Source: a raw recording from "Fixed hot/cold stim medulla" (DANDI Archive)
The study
The authors image neurons of the medulla (hindbrain) in live larval zebrafish by two-photon microscopy while the water flowing past is warmed and cooled, to ask how these neurons represent hot and cold stimuli.

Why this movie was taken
It is one of many optical planes recorded one after another, each during its own run of the same roughly 18 min temperature sequence. This is plane index 13 of fish 73 (6 days post fertilisation, nac -/-; Elavl3-H2B:GCaMP6s; the subject id also mentions vglut, unexplained). The calcium indicator sits in neuronal nuclei; each small spot is a nucleus, brighter when its neuron is active. The field can include regions next to the medulla. One grey panel, 0-1068 s, 171 frames, each a 6.3 s average, so faster events are blurred; 0.893 µm per pixel, 1.3 px smoothing, fixed contrast, gamma 0.75, no motion or bleaching correction; the focal plane may drift and the picture may be rotated or mirrored. Approximate temperatures: 24.9 °C at start; cooling 34-82 s to 20.5; warming in steps 82-227 s to 31.9; cooling 314-419 s to 21.0, then 19.2 by 503 s; warming 503-549 s to 23.9 and 630-668 s to 30.2; cooling 738-817 s to 26.0 and 879-927 s to 20.4; warming 975-1016 s to 26.7; slight cooling to 25.9 by 1055 s, then 27.5 at the end.

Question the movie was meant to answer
Does nuclear fluorescence in this plane change with water temperature, and if so where and when?

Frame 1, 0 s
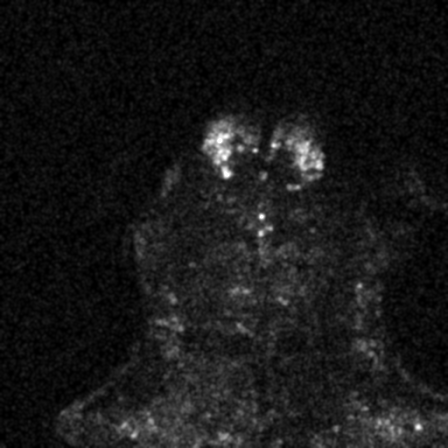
Zebrafish medulla neurons receive temperature information from the skin, with trigeminal and spinal sensory neurons carrying it into the brainstem. In other larval studies, hindbrain circuits transform these inputs into signals that track heating or cooling, absolute temperature or its rate of change, and use them to adjust swimming. Here H2B holds GCaMP6s in neuronal nuclei. When a neuron fires, calcium enters the soma and nucleus, so its spot brightens, slowly enough that sustained activity is reported better than single spikes.

The fish is now near 24.9 °C, before the first cooling begins at 34 s, so this frame gives a starting level. Two paired lobes flanking the midline hold the densest, brightest nuclei, packed in crescents around dark cores that are probably neuropil, where H2B leaves fibres unlabelled. In another plane of this fish the brain narrows into the spinal cord toward this end, so the lobes are caudal and the broad far end is rostral. The lobes are probably caudal medulla, perhaps the inferior olives, though no marker tests that. A few isolated bright nuclei lie along the midline rostral to them, and sparser, dimmer groups occupy the flanks and the rostral end.

Brightness alone does not show activity, since expression, cell density and depth also set it. The test is whether particular nuclei brighten or dim repeatedly with cooling or warming, rather than the whole field shifting through drift or bleaching.

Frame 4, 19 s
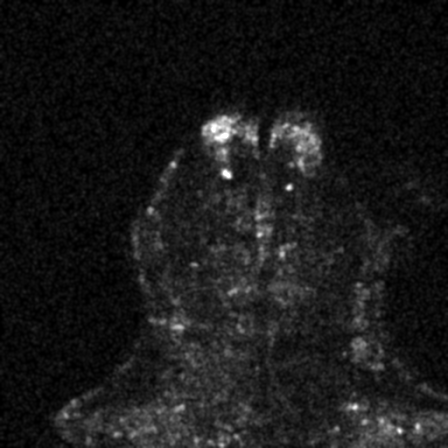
The tissue in focus changes over these 19 s while the water stays near 24.9 °C, so this cannot be a response to the temperature sequence. The caudal lobes lose nuclei from their rostral and lateral arms and about 30% of their brightness, while a line of spots along the brain's lateral margin, probably superficial cells, becomes sharper. Active neurons would brighten within a fixed arrangement of nuclei. Here the arrangement itself is gradually replaced, on both sides and in different tissues, which fits the fish or focal plane settling in depth.

Two bright midline nuclei rostral to the lobes fade in turn, the caudal one first and the other mainly after 13 s. Falling nuclear calcium could contribute, perhaps after a response to the laser switching on, but drift explains it as well. One compact nucleus just rostral to each lobe stays bright or becomes more distinct, making these useful landmarks. The first frame is therefore a poor baseline for later comparisons.

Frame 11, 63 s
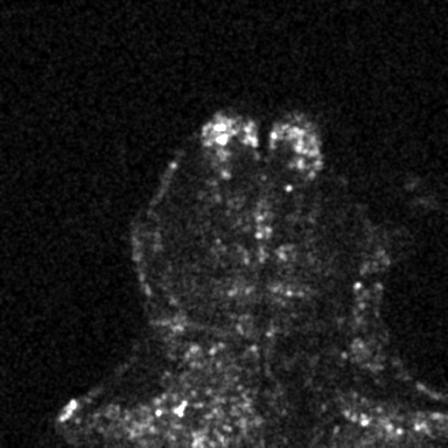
Many neurons probably raise their calcium as the water cools, since nuclei brighten while the brain margin and midline largely hold their arrangement. The rise is staggered. A small cluster in the broad rostral end is already strong at 38 s, a group at that end's lateral tip is bright by 50 s, and one flank nucleus stands out only from 57 s. By 57-63 s many more rostral nuclei emerge, mostly on one side of the midline, and the paired caudal lobes regain brightness, about halfway to their cooling peak by 63 s, near 22 °C.

Neurons driven by falling temperature or by cold itself could produce this sequence. One cooling ramp cannot separate these from spontaneous activity, and the first cluster may have begun rising just before cooling. Colder water can also brighten GCaMP slightly or shift focus, and a tilted plane might explain the one-sidedness.

Of the two compact nuclei beside the lobes, one weakens around the start of cooling and then fluctuates, while the other stays steady.

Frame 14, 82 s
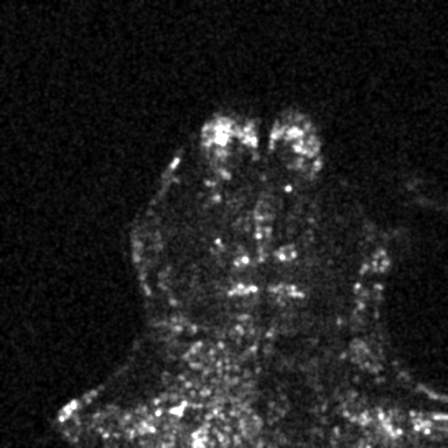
Paired groups of neurons flanking the midline join the cooling-period rise, and their calcium probably builds up on both sides together. Two transverse rows of nuclei and the small clusters just caudal to them brighten from 69 s, near 22 °C, and are strongest at 82 s, as cooling ends near 20.5 °C. One more lateral nucleus emerges mainly at 75 s. Midline nuclei between the clusters change less, and the flank nucleus noted earlier, strong until 69 s, then fades, so the tissue is not brightening uniformly. Matched bilateral cells could be receiving a shared cold-related or locomotor drive, and slow nuclear GCaMP6s would spread their rise over several frames.

Focus is also shifting: a faint fibre-like line across the flank disappears, the brain margin brightens locally, and rostral nuclei look more separate. Some of the symmetric rise may therefore be cells coming into the plane. The lateral nucleus is the cleaner case, since it rises from background about fourfold at a fixed place. Warming now offers a useful test: cold-driven cells should fade in place, whereas drift should alter neighbouring anatomy too.

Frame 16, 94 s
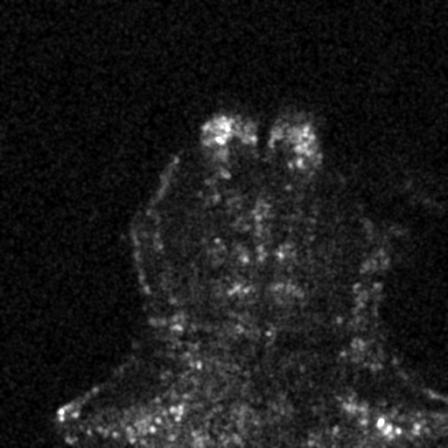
The first warming step probably releases cold-driven neurons. The paired transverse rows and the clusters caudal to them dim by 88 s and have lost more than half of their cooling gain by 94 s, near 22 °C, while single nuclei in the rows merge into a haze. The lateral nucleus that emerged at 75 s fades in place, losing about two thirds of its gain by 94 s. Falling calcium in cells released from cold drive could do this over about 12 s, as nuclear GCaMP6s decays slowly.

Tissue in focus changes at the same time. The compact nucleus that had stayed steady beside one lobe also nearly vanishes, and the bright spot on the brain margin becomes a faint line. Many rostral nuclei blur, while a pair at the lateral rostral end, opposite the earlier cluster, stands out more. This mixed replacement points to an added shift, perhaps from the temperature change itself. Both probably contribute here, because the cells that brightened in the cold lose the most; whether the same nuclei return during the next cooling will be the test.

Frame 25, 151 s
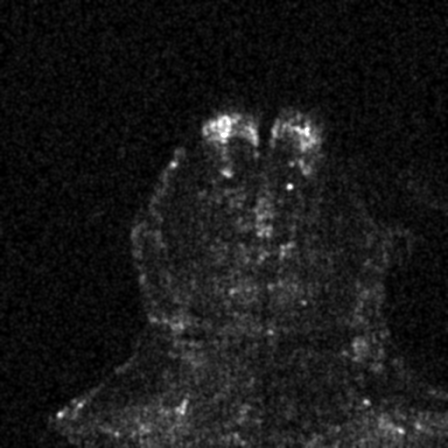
Cold-active neurons finish losing their signal as the water nears 24 °C. The paired transverse rows, the clusters beside them and the lateral nucleus are back near baseline by 101-107 s. Most of this loss comes before the clearest focus shift, so release from cold explains it better than depth. Between 101 and 113 s the compact nucleus beside one lobe then returns sharply, a spot on the brain margin appears and that lobe loses rostro-lateral nuclei. Several structures changing together point to depth, and suggest that the compact nucleus was also out of focus at 94 s.

The plane then holds better, and the water holds near 24.4 °C until 143 s. By 126-132 s, nuclei toward the rostral part of the midline column and the compact nucleus beside the other lobe brighten, the latter easing by 151 s. Temperature was steady, so warming itself cannot have triggered these gains, though a mild-warmth signal remains possible. Bright lateral rostral nuclei weaken after 113 s, as cells slowly released from cold might, although the rostral end also blurs.

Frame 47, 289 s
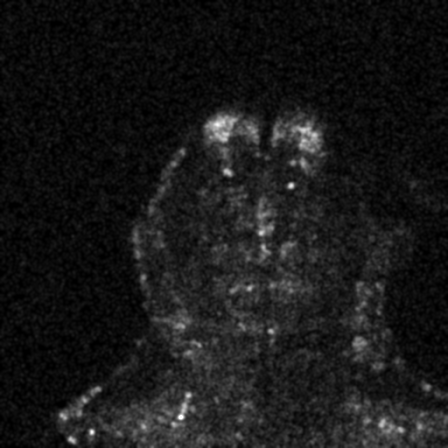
Some neurons of the transverse rows probably respond to heating. Nuclei on one side of the midline brighten strongly at 220-232 s, close to 31.9 °C, then fade into the background by 245-251 s although the water stays hot. A weaker rise at 170-182 s, easing by 195 s, follows the previous step, which ended near 28.6 °C at 168 s. Two heating steps have thus each ended in a transient in the same row. The compact nuclei beside the lobes and the midline column hold through the larger one, so a local calcium rise explains it better than drift. The fading in steady heat suggests a signal for warming, or a swim bout that strong heating provokes, rather than for absolute heat. Some of these nuclei sit beside those that rose in cooling, so the row appears to hold mixed neurons.

Rostral midline nuclei stay visible through the hot plateau. A single nucleus farther rostral strengthens from 163 s, is brightest at 220-232 s and remains clear until about 260 s, so it may report sustained warmth, but slow drift competes: the lobes turn hazier, and by 289 s a rostral chain of nuclei and nearby margin spots sharpen.

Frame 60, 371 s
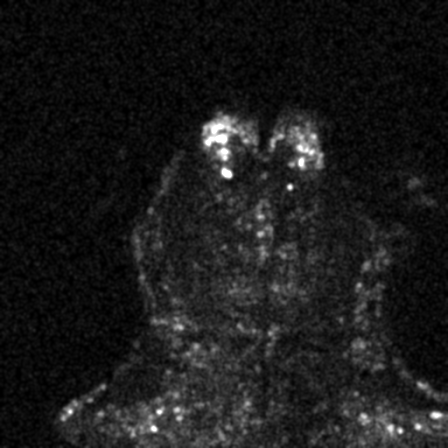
Neurons in both caudal lobes probably raise their calcium early in the second cooling, repeating the lobe brightening of the first. Little changes until 314 s. The compact nucleus beside one lobe then strengthens by 327-346 s, dips at 358 s and is brightest at 371 s, while discrete nuclei in the rostro-lateral parts of both lobes emerge from 346 s. The lobes pass half of their rise near 352 s, at about 27 °C. The opposite compact nucleus and the midline column do not rise, which argues against cold simply brightening all GCaMP. If the ramp is even, the water is still near 26 °C, warmer than at the start, so a thermal response would follow falling temperature rather than absolute cold.

The transverse rows do not join. Their rise in the first cooling came only near 22 °C, so the water has not yet reached the range that would test them.

Drift still competes: the rostral chain disappears by 358 s as other nuclei there sharpen, and the spotted brain margin becomes a smooth line. Some lobe nuclei may therefore be newly in focus.

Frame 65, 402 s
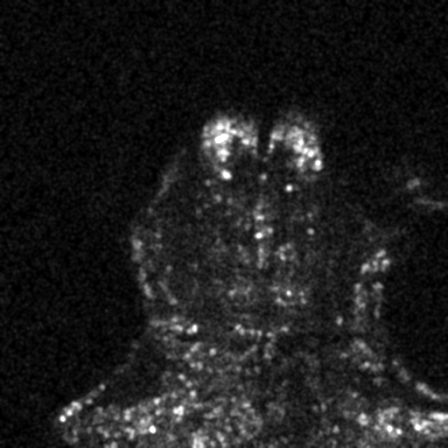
Neurons in the transverse rows and rostral end probably raise their calcium late in this cooling, repeating the late rise of the first ramp. Row nuclei emerge from haze at 383 s, more strongly on one side of the midline, and one is distinct by 390-402 s, while the cluster caudal to them becomes clearer. Rostral nuclei multiply from 390 s, passing half of their rise near 396 s at about 23 °C, and a lateral nucleus appears at 402 s. The water passes below the starting 24.9 °C around then, so these cells may need absolute cold, not just cooling, unlike the lobes, which rose while it was still warm.

A midline nucleus also brightens from 383 s, so it does not simply report warmth. The compact nucleus beside one lobe weakens by 383-390 s despite continued cooling, suggesting adaptation or lost focus.

Drift remains a rival, because the brain margin turns spotted again and a line outside the brain sharpens. The rows should hold through the cold below 21 °C if absolute cold drives them.

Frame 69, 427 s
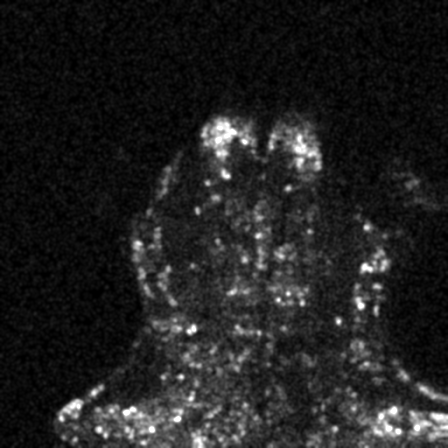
Neurons in the transverse rows probably keep their calcium raised as the water falls toward 21 °C and the ramp flattens after 419 s. The single strong nucleus at 402 s gains several neighbours by 415 s, which stay distinct to 427 s, and the weaker row across the midline has one clear nucleus by 427 s. The lateral nucleus that marked the first cold period is back at the same place from 415 s, which a new depth would not easily produce. So far this fits a signal for absolute cold, although slow nuclear calcium decay could also carry a cooling response this long.

A nucleus in the cluster on the weaker side, also bright at 82 s, emerges at 415 s, peaks at 421 s and then eases, so this cold-period cell responds briefly this time. The caudal midline nucleus fades by 421-427 s, while a brighter midline nucleus and the second compact nucleus dim by 427 s, so cold does not brighten every neuron.

New depth may explain some gains: an oblique chain rostral to one lobe appears nucleus by nucleus, ending in a lateral cell bright at 427 s, while outer flank spots and the brain margin sharpen together.

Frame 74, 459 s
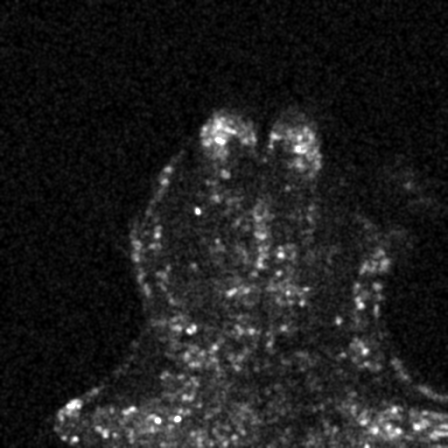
A lateral neuron at the end of the oblique chain rostral to one lobe probably fires a second time in the deep cold. Its nucleus, bright at 427 s, almost disappears by 440-446 s, brightens abruptly at 452 s and by 459 s far exceeds its earlier level, while the other chain nuclei hold or weaken. A local calcium rise explains that better than drift, although a nucleus entering focus could look similar. Abrupt, separate transients under slow cooling suggest spontaneous or swim-related firing rather than a steady temperature signal.

The transverse rows remain visible 40 s after the steep ramp ended, with the weaker side clearer by 452-459 s and the stronger side's brightest nucleus easing after 446 s. This favours sustained cold drive over slow decay from the steep ramp, but cooling continues slowly. The lobes and rostral end behave differently and already lose signal, so they probably respond more to cooling itself or adapt.

A short rostral chain brightens at 433-446 s and then fades, as does the bright midline nucleus. Outer flank spots soften over the same period and partly return, so a brief depth excursion may explain both.

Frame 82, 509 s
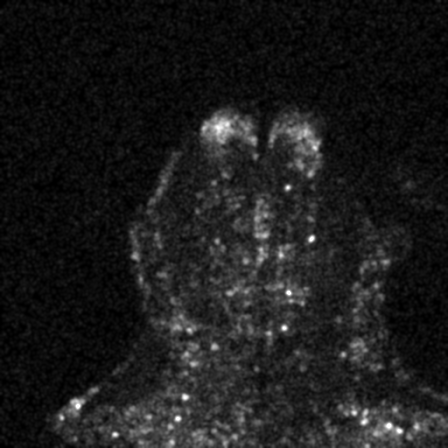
Single neurons probably fire in repeated bursts in the deepest cold, while the transverse rows as a whole keep nearly all of their signal. The lateral nucleus that flared at 452-459 s is well down by 471-484 s, flares again at 496 s and is faint at 509 s, while the spots on the brain margin hold through the first decline. Recurrent transients of a few tens of seconds fit intermittent firing better than drift or a steady cold signal. A different lateral nucleus across the midline, faint at 490 s, is clear at 503 s and strongest at 509 s; its rise straddles the turn to warming, so it cannot be assigned to either.

One nucleus in the stronger row stays bright to 509 s, and mean brightness across both rows at 480-503 s is about what it was near 420 s, although individual neighbours soften. Cold-sustained activity is therefore likely. The lobes and rostral end have meanwhile lost much of their gain although the water kept cooling slowly toward 19.2 °C, so those cells probably adapt or follow cooling itself. Depth also changes: from 484 s the brain margin smooths and lobe nuclei blur.

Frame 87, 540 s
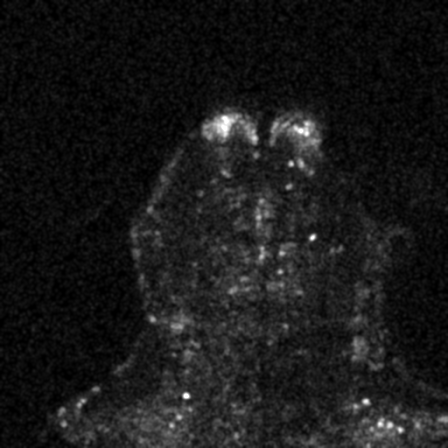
Cold-active neurons in the transverse rows probably lose calcium as the water warms, the release expected of cold-driven cells. The stronger row's lasting nucleus is weaker at 515 s, returns at 521 s, then drops sharply by 528 s, near 22 °C, and is at background by 540 s. Both rows together have lost half of their cold-period gain by about 521 s, near 21 °C. The dip at 515 s is probably depth: nuclei rostral to one lobe and beside the midline appear then. The loss at 528 s is more convincing because the nearby lobes look much as at 521 s. A midline nucleus fades more slowly, mainly by 534-540 s, and could be another released cell.

The rostral end also dims, reaching half at about 528-534 s, while the lobes stay level or rise slightly. Fading is thus confined to regions that had brightened late in the cold, although the brain margin softens and some of the rostral loss may be focus.

Not every cell bright in the cold follows. The lateral nucleus that rose around the turn to warming stays strong to 540 s, unlike the flaring cell across the midline, which is dark by 528 s, and one rostral nucleus also persists.

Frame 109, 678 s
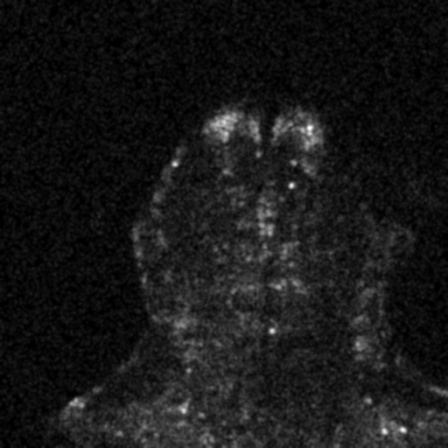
Many neurons probably fire together at 584 s, although the water stays near 24 °C. Nuclei beside the midline, in the flanks and across the rostral end jump at once, lifting the whole field by about 20%, remain partly bright at 591 s and decay by 597-603 s. The tissue also shifts by nearly 1 µm, so a swim or struggle is the likely event. Movement alone fits less well, because the shift persists while the brightness decays as nuclear GCaMP6s would. Similar bursts appear at 578-584 s in two other planes of this fish, recorded in separate runs, so something recurring in the sequence may trigger it.

The lateral neuron that rose around the turn to warming loses calcium slowly, from near full strength at 553 s to half by about 590 s and almost nothing by 609 s. This could be a late release from cold or the end of a spontaneous bout.

As heating resumes at 630 s, row nuclei on one side of the midline emerge by 653 s and peak at 666-672 s, near 30.2 °C, echoing the 220 s response to heating. The caudal lobes dim, opposite to their cooling rise, but also look hazier.

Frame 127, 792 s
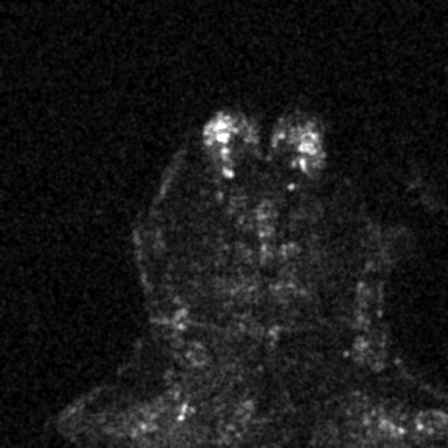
Neurons in and just rostral to both caudal lobes probably raise their calcium as the water cools from 30.2 °C, the third cooling in which the lobes brighten. Both lobes change little through the hot plateau, then gain discrete bright nuclei by 773 s, when about half of their rise is complete, especially in their rostro-lateral parts, and hold them at 792 s. If the ramp is even, the water is still near 27-28 °C, so falling temperature or release from heat fits better than absolute cold. The opposite compact nucleus holds until 785 s or so and then dims as the midline column weakens, so brightening is not general.

The compact nucleus beside one lobe complicates this: it sharpens slightly from 716 to 735 s, before cooling could act, but its large gain comes at 766 s, with the lobes. Focus also shifts, as the lobes lose their medial arms and a fibre-like line crosses the flank by 792 s.

The transverse-row nuclei soften by 697 s while heat persists, as they did after 232 s, again suggesting a transient response to heating. They show no clear rise yet, consistent with needing colder water.

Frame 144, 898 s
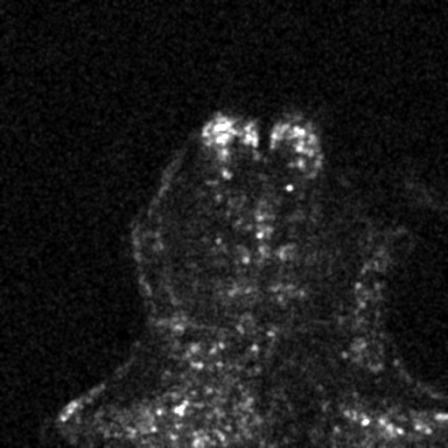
Neurons in the rostral end and near the midline probably raise their calcium as the fourth cooling bites. Between 880 and 898 s many rostral nuclei emerge, mostly on one side of the midline as in the first cooling. Nuclei in and beside the midline column and the lateral nucleus of earlier cold periods also appear, while the transverse rows become only slightly clearer. If the ramp is even, the water is near 23 °C. The slower cooling from 30.2 to 26 °C drew almost no such response, so these cells may need colder water, or faster cooling.

The caudal lobes behave differently. They peak at 817-823 s, as the previous ramp ends, fall by about 10% until 867 s while the water still drifts from 26.0 down to 24.3 °C, and climb again as soon as cooling quickens after 879 s. A signal for how fast the water cools fits this better than one for absolute cold.

Focus is a rival for the rostral gains: the lobes' medial arms return and the far brain margin sharpens in the same step. The second compact nucleus brightens by 829-842 s during the slow drift and stays bright, so that gain was not tied to a ramp. Its counterpart weakens, again failing to follow cooling consistently.

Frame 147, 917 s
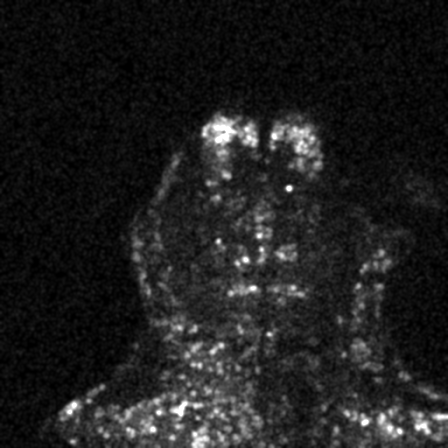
Neurons in both transverse rows and the clusters caudal to them probably raise their calcium as the water cools toward about 21.2 °C, if the ramp is even. The rows strengthen at 905 s and stand out on both sides of the midline by 911-917 s, when a second nucleus appears beside the bright one in one cluster and the opposite cluster becomes clearer. The lateral nucleus nearby is bright again at its old place. This is the third late rise in cooling into this range. The rows pass half of it at about 22 °C each time (69, 408 and 911 s), and it was absent when cooling slowed at 26 °C. Absolute cold therefore fits well, although that ramp was also slower. The compact nucleus beside one lobe holds steady, so the gain is selective.

Rostral nuclei also multiply, but one near the midline fades by 905 s and the fibre-like line vanishes by 911 s, as it did near the end of the first cooling. Cooling may therefore shift the tissue the same way each time. Such a shift could bring cells into focus, but it would not by itself favour the same nuclei at nearly the same temperature.

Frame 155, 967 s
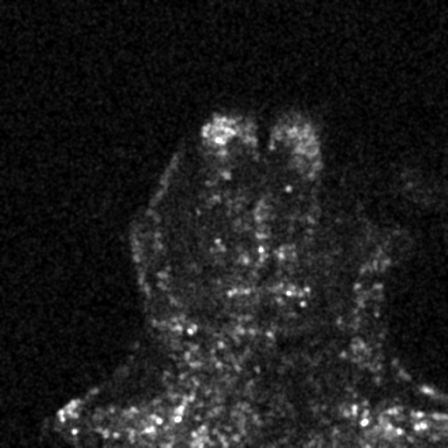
Neurons of the transverse rows probably diverge once the steep ramp ends at 927 s and the water drifts from 20.4 toward 19.2 °C. On one side of the midline, the row's brightest nucleus fades into its neighbours by 936 s, while a nucleus in the opposite row strengthens to full brightness by 942 s and holds to 967 s. The cluster beside the fading row also weakens, losing its second nucleus by 936 s and much of its main nucleus's signal by 949 s. Some cells may therefore adapt or respond to cooling itself, while others sustain activity in the cold. Both rows together keep about 90% of their peak to 967 s, so the sustained part dominates there, whereas the lobes and rostral end fall steadily.

A midline nucleus remains bright, and a rostral flank nucleus stands out from 936 s. The lateral neuron that flared in the previous deep cold flashes again briefly at 961 s, supporting intermittent firing.

Depth confounds later changes: by 961 s the compact nucleus beside one lobe dims sharply, that lobe grows hazy and many rostral nuclei blur. A spot emerging rostral to the stronger row then may therefore be newly active or newly in focus.

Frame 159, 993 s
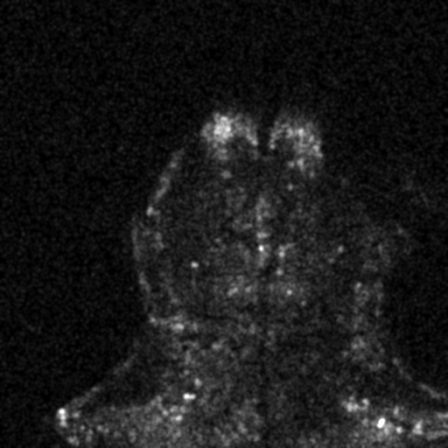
Cold-active neurons of the transverse rows probably lose calcium as warming resumes, much as they did in the warming after 503 s. Both rows stay distinct at 974 s, soften from 980 s and collapse into haze by 993 s, when the water is only near 21-22 °C because it warmed slowly until 987 s. The row nucleus that held through the cold stays near full brightness to 980 s and halves by 993 s, as the lateral nucleus does. That is the release expected of cells driven by cold, though nuclear calcium falls slowly. The midline nucleus stays bright, so signal loss is not uniform, and so far that cell does not follow the rows.

Depth competes in the last step: the lobes' medial arms return and several isolated nuclei appear beside the midline and laterally together at 993 s. Many rostral nuclei blur from 980 s, as in earlier warmings.

Against that fading, one rostral nucleus appears at 980 s, peaks at 986 s and dims, while its neighbour stays bright, and another across the midline is bright by 986 s. These could be warming-recruited neurons or cells newly in focus. The second compact nucleus fades by 986-993 s, again making it an inconsistent thermal reporter.

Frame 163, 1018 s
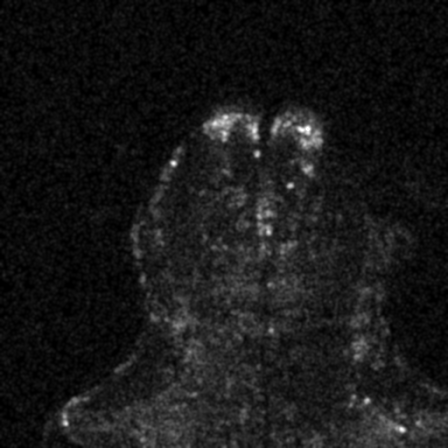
Cold-active neurons finish losing calcium as the water warms to 26.7 °C, while a depth shift adds to the change. The last distinct transverse-row nuclei dissolve by 999-1005 s, near 23-24 °C, and the lateral cold-period nucleus is at background by 1005 s. The midline nucleus weakens at 999 s and blurs into its surroundings by 1005 s, so it does follow the rows, with a slower release from cold.

The compact nucleus beside one lobe sharpens from 999 to 1005 s while a spot on the brain margin brightens, rostro-lateral lobe nuclei thin out and most rostral nuclei vanish. Much of this combination accompanied the first warming at 101-113 s, suggesting that warming moves the tissue similarly each time. The isolated lateral nuclei of 993 s are gone by 1005 s, so they were probably passing through focus. A nucleus in the gap between the lobes emerges from 1005 s and strengthens, while the caudal midline column clears; neither can be separated from the shift.

The heating transient seen earlier in one row does not appear by 1018 s. This ramp ends below the 28-32 °C of the previous heating steps, so those cells may need stronger heat.

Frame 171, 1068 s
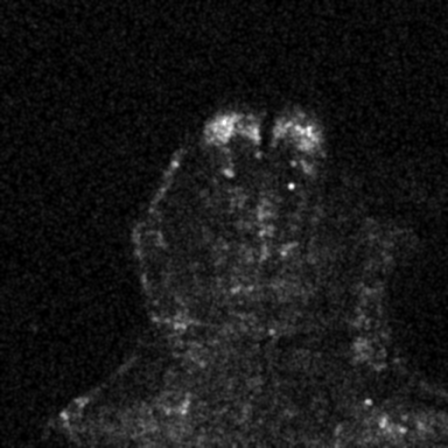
Rostral neurons on one side of the midline probably fire as the water holds near 26-27 °C. One nucleus rises from 1037 s and is brightest at 1043 s, neighbours join by 1049 s, and a weaker group remains at 1068 s. The midline column and brain margin change little at the onset, so a local calcium rise fits better than drift. The same spot was also bright near 691 s, in hot water, so spontaneous or swim-related activity is as likely as a thermal response.

The caudal lobes brighten by about 15% between 1030 and 1055 s, as the water cools by only 1.1 °C, and the compact nucleus beside one of them follows at 1055 s. This small rise, well above the cold range, again suits a response to cooling itself.

Focus then shifts. By 1062 s the midline column dims, the brain margin smooths and both compact nuclei sharpen. The nucleus in the interlobe gap has faded since 1043 s. One or two row nuclei reappear faintly at 1062 s, too weakly to count as a response.

Overall, the rows, clusters and rostral end have brightened in each deep cooling, and the lobes in every cooling ramp, although temperature-linked drift still blurs single-cell detail.

